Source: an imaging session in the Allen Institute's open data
# Held down by pictures, pushed up by arousal: VIP interneurons in a mouse that earned no reward

This mouse was supposed to lick for water whenever a flashing picture changed. In an hour containing 359 changes it registered one lick and received no water. It was far from asleep. It ran for 57% of the hour, and its pupil was 29% wider in the last quarter than in the first.

Unless the lick sensor failed, the session therefore separates two things that usually come together, being aroused and working for reward. Twenty VIP interneurons in the primary visual cortex still produced a pattern known from working animals: a ramp of activity before each picture, and a larger one when a picture failed to appear. The population's ramp between pictures was missing for the first ten minutes or so and then emerged, as if the cells were learning the rhythm. Yet it also rose and fell with the pupil, so growing arousal could explain much of its emergence. Most of what these cells did fits a contest in which pictures hold them down and arousal pushes them up.

## The cells and the experiment

VIP cells are inhibitory neurons named for the vasoactive intestinal peptide they make. Other work shows that they inhibit somatostatin interneurons, which inhibit both pyramidal cells and the VIP cells themselves. Active VIP cells can thus lift inhibition from the local circuit. Locomotion activates them, and high-contrast gratings suppress them (eLife 2020, PMC7591255). Acetylcholine from the basal forebrain excites them, notably through nicotinic receptors (Frontiers in Systems Neuroscience 2013, PMC3540901). In the task used here, novel pictures drive VIP cells, whereas familiar pictures suppress them and leave them ramping in the gaps (Garrett and colleagues, eLife 2020, PMC7043888).

The cells in this session lay 175 µm deep, in layer 2/3 of a 143-day-old male, and were imaged with the calcium indicator GCaMP6f. One of eight natural pictures appeared for 250 ms every 750 ms, with grey in between, and repeated until it was replaced by another. On 183 occasions a flash was omitted. Five minutes of grey screen came before and after the hour, and ten showings of a 30-second film ended the session. The pictures were not the ones the mouse had trained on, but this was its fourth session with them.

"Activity" below is the percentage by which a cell's fluorescence exceeds its quiet level, averaged over the 20 cells unless stated. That level includes a large constant background, so the percentages understate the true changes. Values near 1% are close to silence. Differences are given in percentage points, and ± marks a standard error. A little screen light reached the detector. It confirmed picture timing to within one imaging frame, and it was subtracted along with the glow of the surrounding tissue.

## 1. Flashing pictures hold down the whole population

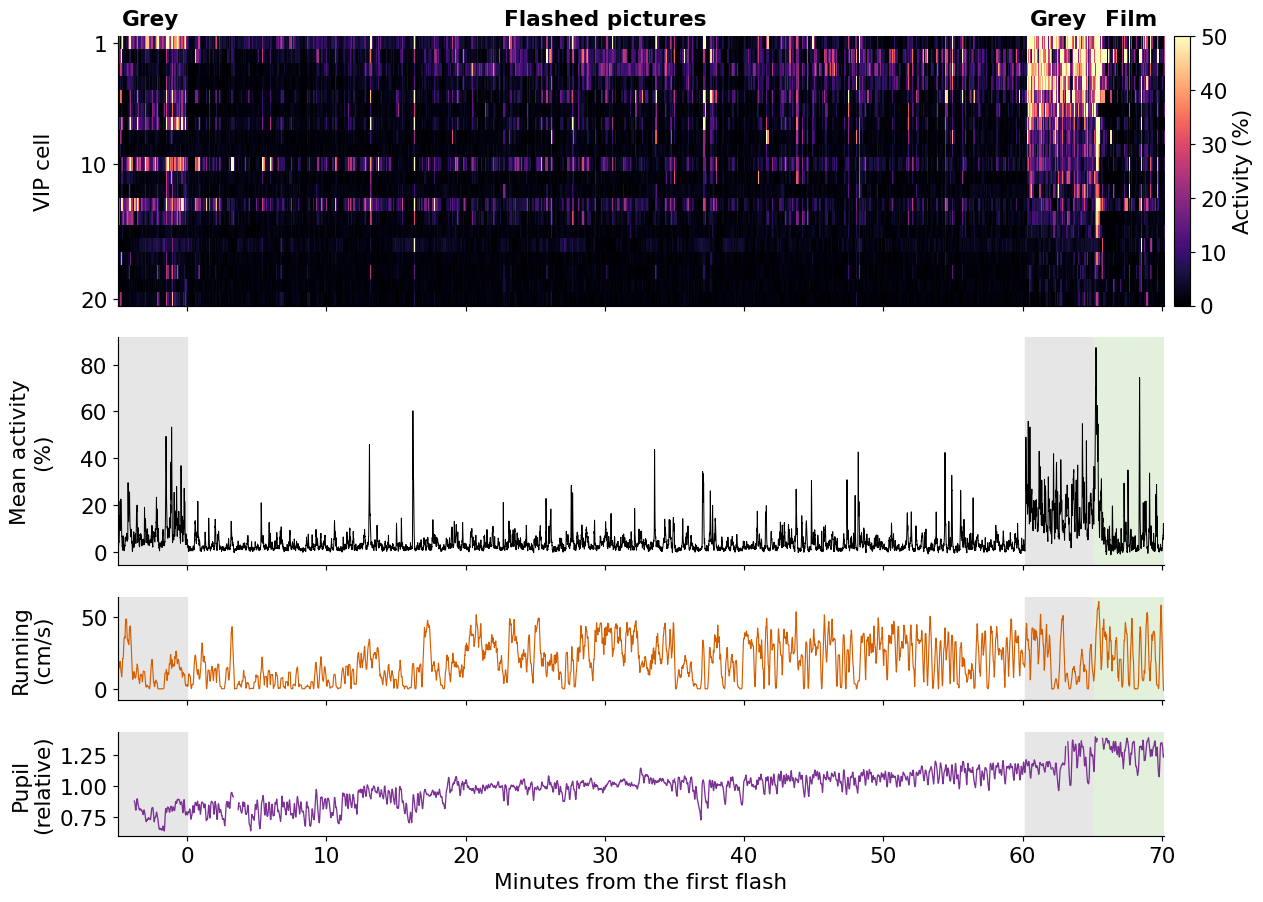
The figure shows every cell across the session, above the population mean, running speed and pupil diameter. The cells were far quieter while pictures flashed than when there was nothing to see. Activity averaged 9.2% on the opening grey screen and 2.9% in the first five minutes of flashes. It was 3.4% in the last five minutes of flashes and 17.8% on the grey screen that followed.

Nineteen of the 20 cells fell at the first boundary, and all 20 rose at the second. Calcium events, a closer proxy for firing, changed nine- to tenfold at both. Within the hour of flashes, neighbouring five-minute stretches never differed by more than 1.5 points.

Running cannot explain this. The mouse ran 56% of the time on both sides of the second boundary. The cells were much more active when it stood still facing the closing grey screen (15.7%) than when it ran during the last flashes (4.3%). Nor was the late activity a brief rebound, since it stayed between 16% and 20% in each of the five minutes.

The screen is grey for two thirds of every flash cycle, so each picture's effect must outlast the picture. The probable cause is that large, contrast-rich pictures recruit somatostatin cells, whose inhibition of VIP cells does not wear off in half a second. Somatostatin cells were not recorded here, so this is an inference from other work.

## 2. The ramp between pictures appears as the mouse becomes aroused

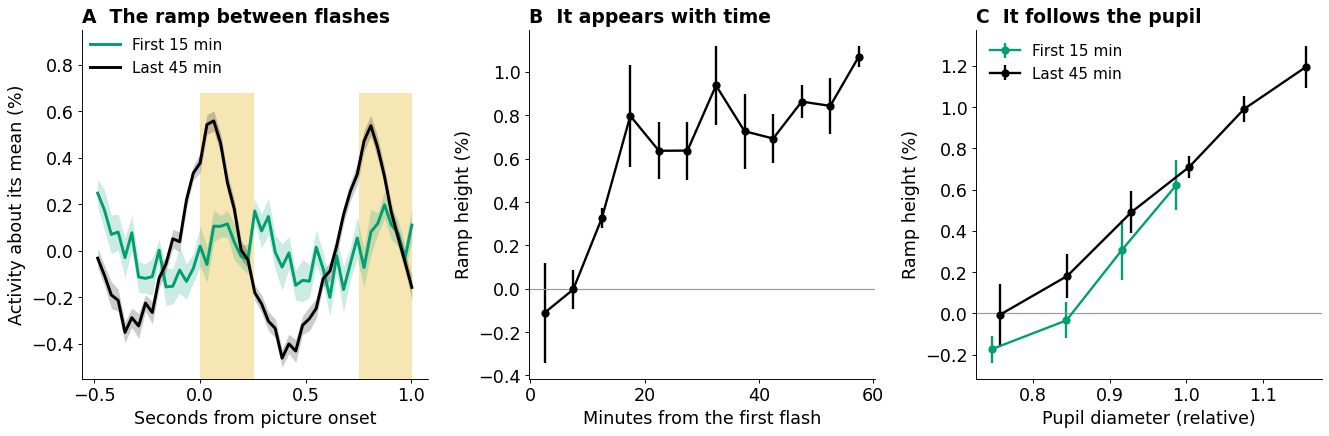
In the last 45 minutes, activity began to climb about 350 ms before each picture, peaked about 65 ms after it appeared, and then fell (panel A; yellow bands mark pictures). Fourteen of the 20 cells had this rhythm. It is the pattern reported for familiar pictures, so by the fourth session these pictures had largely stopped acting as novel ones.

The ramp measured 0.80 ± 0.05 points from trough to peak in those 45 minutes. In the first 15 minutes it measured 0.07 ± 0.09, and only a few cells showed it reliably. It grew mostly between the tenth and twentieth minutes (panel B).

Over the same period the mouse became more active, and its mean speed rose from 10 to 23 cm/s. Speed alone did not account for the growth: at matched speeds the ramp still rose from 0.28 to 0.85 points. The pupil was more telling. Within five-minute stretches, the ramp averaged 0.24 points for the third of flashes with the narrowest pupil and 0.84 for the third with the widest. Early and late flashes fell on nearly the same curve of ramp height against pupil diameter (panel C). With both pupil and speed accounted for, the gap between early and late shrank from 0.73 to 0.22 ± 0.13 points.

Arousal and elapsed time are nevertheless hard to separate, because the pupil widened throughout the hour (rank correlation 0.81). The early moments with a wide pupil, which carried a ramp of 0.6 points, nearly all came in the last three of those 15 minutes. Focus drift probably contributes too. The ramp grew nearly twice as much in the ten cells whose resting fluorescence brightened as in the ten that faded, although even the latter rose from 0.28 to 0.81 points.

A plausible mechanism is that arousal supplies steady excitation, perhaps cholinergic, and each picture interrupts it. Without that excitation the cells do not reach threshold in the half second between pictures, and no ramp shows. Learning or a fading trace of novelty may also contribute, since in the first ten minutes activity instead peaked just after each picture, by about 0.3 points. The ramp evidently needs no reward on the day, although earlier rewarded training may have built it.

## 3. An omitted picture lets the ramp continue

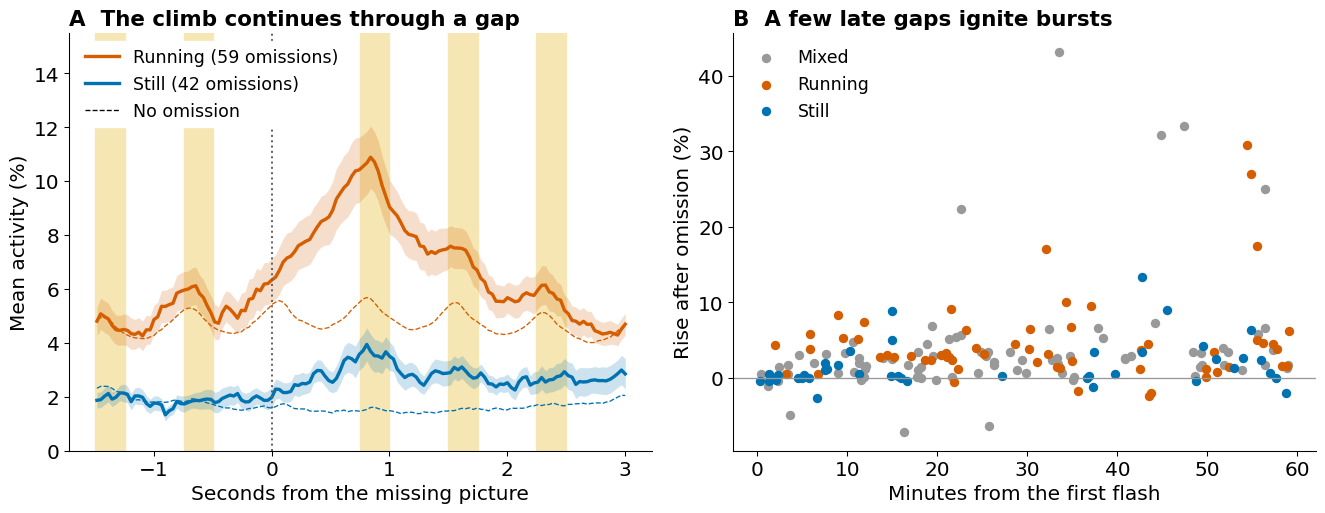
When a picture failed to appear, 16 of the 20 cells kept climbing (panel A). The population gained a mean of 3.6 points and a median of 2.4, against a mean of 0.2 over the same interval of an ordinary cycle. Half a second after the picture was due, calcium events reached about ten times their average for the hour. Within 250 ms of the next picture they were below that average.

This looks more like continued recovery than a signal that a prediction has failed. The climb started before the picture was due. The cells with the largest ordinary ramps had the largest omission responses (rank correlation 0.87, partly because bright cells show more of both). On all eight occasions when two or more pictures were skipped in a row, activity rose further, from a median gain of 2.1 points after the first gap to 7.1 after the second. Electrical recordings in this task likewise found that visual cortical firing ramps straight through an omission without a break (Science Advances 2025, PMC12094227).

The climb depended on the animal's state. Its median was 3.1 points during steady running and 0.4 during stillness, although both exceeded ordinary cycles in the same state. In the last 45 minutes the contrast was smaller, 2.9 against 1.1. Overall the climb grew from 1.1 points in the first 15 minutes to 2.6 afterwards, but it showed no growth among omissions that occurred during running. The very last flash of the hour showed how slow the release can be in a still animal. The cells stayed silent for about two seconds, then surged about a second before the mouse broke into a run.

One result sits less comfortably with simple recovery. The size of the climb did not detectably depend on which picture preceded the gap, or on how often it had repeated, although both affected activity between flashes.

## 4. Occasionally the population ignites

The average omission response hides a very uneven distribution (panel B above). The largest tenth of omissions supplied 53% of the summed response. Most gaps produced a few points of activity, while a handful produced 20 to 43.

These belonged to a wider class of population bursts. Mean activity formed a peak above 20% on 27 occasions during the hour. A typical burst lasted 1.6 seconds at half height and recruited 11 of the 20 cells. Ten bursts peaked 0.4 to 1.2 seconds after an omission, where chance would place about one. Nine of those ten fell in the second half hour, and five came while the mouse stood still, three of them just after a run had ended. All the other 17 came during running.

Brain movement was about the same during bursts as at other times, and the signal in cell bodies was about six times that in the surrounding tissue. The bursts therefore appear to be real, shared firing.

One guess at their origin is the mutual inhibition between VIP and somatostatin cells. Once enough VIP cells escape, they suppress their own source of inhibition and free their neighbours. A sudden shared input, such as a pulse of acetylcholine, would look much the same. In either case, the strongest disinhibition that this population can offer during the flashes comes in rare episodes of a second or two.

## 5. The picture sets how far running can raise activity

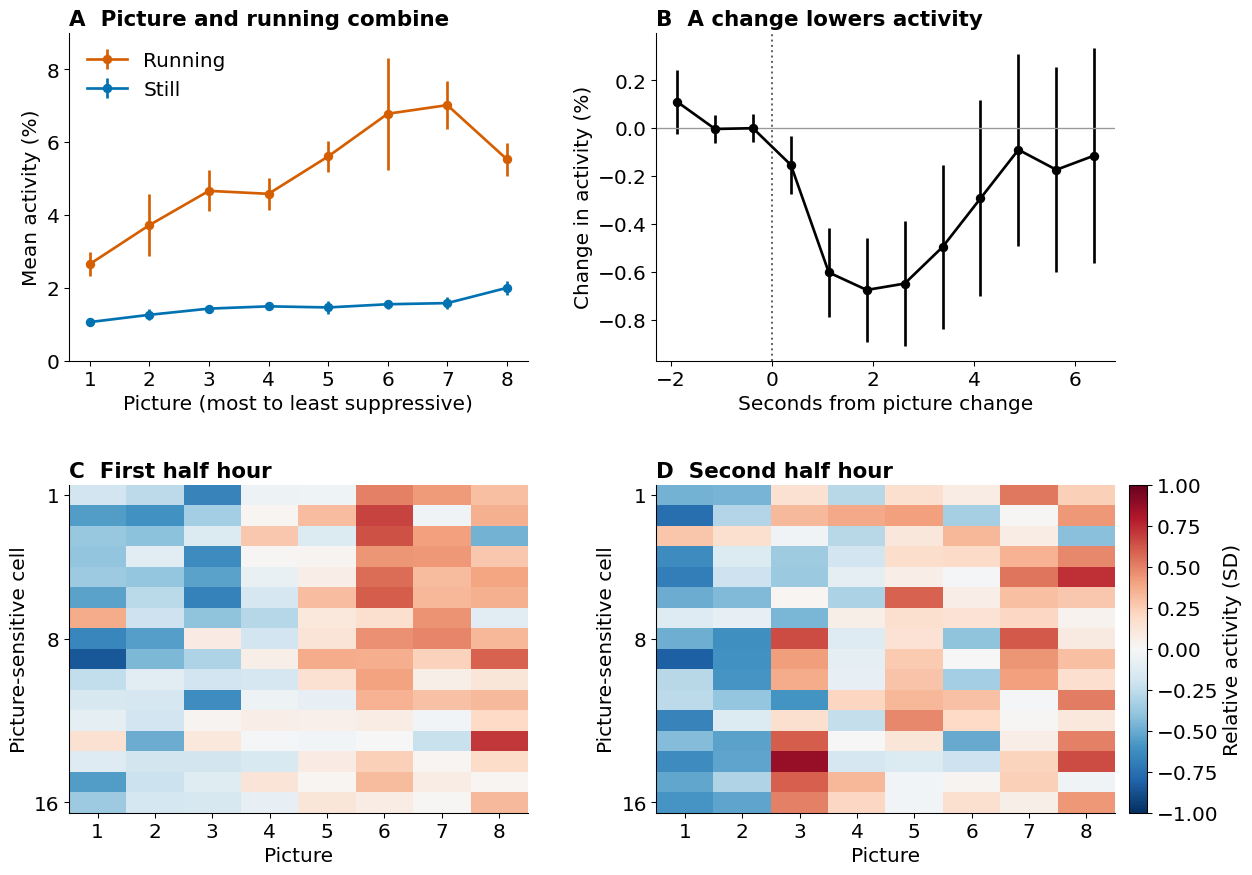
Fifteen cells were more active when the mouse ran, and two were slightly less so. Across 105 starts, speed and pupil reached half their rise in 0.5 to 0.6 seconds, whereas VIP fluorescence took 1.5 seconds. Most of that lag can be put down to the slow calcium signal, and allowing for its decay gives about 0.8 seconds. The cells did outlast the initial sprint, peaking about four seconds after the start and two seconds after speed did.

How high activity went depended on the picture (panel A). During running, it ranged from 2.7% with the most suppressive picture to 7.0% with one of the mildest. During stillness all eight pictures left it between 1.1% and 2.0%. When pictures were ranked on half of the trials and tested on the rest, running added 2.1 points under the two most suppressive and 4.1 under the two mildest. The mouse ran at about 42 cm/s in both cases. Removing the pictures altogether did not enlarge the effect further, as running added only about 3 points on either grey screen.

Sixteen cells distinguished among the pictures after allowing for speed, pupil and time. They largely agreed, and 13 of them were quietest for one of the same two pictures. Their selectivity was mostly a difference in level that lasted through the grey gaps. A VIP cell's "preferred" picture here is best understood as the one that suppresses it least.

The probable mechanism is that the cells sample a common pool of inhibition, whose strength depends on how well a picture drives this patch of cortex. Whether picture and running truly multiply is less certain. The interaction was clear when the largest bursts were capped (p = 0.003) but marginal otherwise (p = 0.08). Two inputs that simply add, followed by a firing threshold, could produce it.

## 6. Preferences persist only in part across the hour

Panels C and D show the 16 picture-sensitive cells in each half hour, with blue for lower activity and red for higher. The two most suppressive pictures remained suppressive. The population's pattern in one half identified the picture in the other half 26% of the time, against a chance level of 12.5%.

The details moved, however. A typical cell's profile across the eight pictures correlated at 0.57 between the halves. Randomly mixed halves gave 0.79 (95% range 0.67 to 0.87), so noise does not explain the difference. Seven of the 16 cells kept the same most suppressive picture, close to the eight expected from mixed halves. No more than four kept the same favourite, although favourites were fragile even in mixed halves, where about six were kept.

Much of the shift was shared, and it centred on two pictures. Median activity under picture 3 rose from 2.0% to 3.3%, while under picture 6 it fell from 3.6% to 3.0%. A change in focus should scale a cell's responses to all pictures together, so it is a poor explanation for this reordering. A change in the common input is more likely. It might reflect adaptation to particular pictures, or the effect of a widening pupil on the retinal image.

## 7. A new picture slightly deepens suppression, and repetition relieves it

No cell was significantly excited by a picture change in the first 0.4 seconds. Instead, activity sagged over the next two seconds by a mean of 0.63 ± 0.20 points, about a sixth of its previous level (panel B above, for changes with no omission nearby). The median fall was a quarter of a point. Seven cells showed the dip individually. The mouse slowed slightly after changes, but only enough to explain about 0.1 points.

The dip faded in about five seconds. Within a series of identical flashes, activity rose from 3.0% over the first three repeats to 3.6% over the seventh to twelfth. These cells thus seem to adapt in the opposite direction to a typical sensory neuron, growing more active as a stimulus repeats.

That is what one would expect if a fresh picture drives unadapted pyramidal cells, and through them inhibition, more strongly than a repeated one. The effect is small. It differed clearly from stretches of unchanged pictures, but could not be distinguished from the noisy estimate given by 37 scheduled sham changes (a fall of 0.21 ± 0.36 points).

## 8. The first seconds of the film break the rule

If rich visual input always suppressed these cells, the film should have silenced them. Its first showing instead produced the strongest sustained activity of the session. Over the first 16 seconds the population averaged 54%, about twice the level of any earlier stretch of that length. The same footage gave between 2.5% and 13% on the nine later showings, and 18 of the 20 cells were most active on the first.

Speed does not explain the difference. The mouse ran at 39 cm/s during the first showing and at 33 cm/s during the third, when activity was 2.6%. After the first showing the film suppressed the cells much as the pictures had, to a mean of 6.0% against 17.8% on the preceding grey screen. The cells then followed its content only weakly, with a median correlation of 0.12 between showings.

The pupil widened abruptly as the film began, but it is a poor guide to arousal here. Judging by the stray screen light, the film was darker than the grey screen, and the pupil was still very wide during the quiet third showing. A reasonable guess is that sudden motion after five blank minutes caused a surge of arousal or novelty-related input strong enough to override visual suppression. It happened once, so those two cannot be separated. It does show that the cells' quietness during the hour was not a loss of the ability to respond.

## What the session says about the circuit

In this mouse, VIP cells were most active when the animal was aroused and the screen was empty, and once when the scene changed dramatically. If they disinhibit pyramidal cells as other work indicates, they would raise cortical sensitivity when an alert animal is receiving little input, and withdraw that help within a fraction of a second when a strong picture arrives. Much of their apparent anticipation could follow from this arrangement without any estimate of when the next picture is due. The interval between flashes never varied, so the session cannot exclude a learned timer whose output is scaled by arousal.

These are 20 cells in one plane of one animal, and a few may be dendrites or cell bodies at the edge of focus. The plane apparently drifted, since 16 cells changed their resting brightness above background by more than 1.5-fold. That drift largely predicts which cells dominate the first and second grey periods (rank correlation 0.80), so the difference between those two periods should not be read as plasticity. The suppression by flashes, the omission response and the effect of running all rest on comparisons over seconds or adjacent minutes, and are the firmest results.

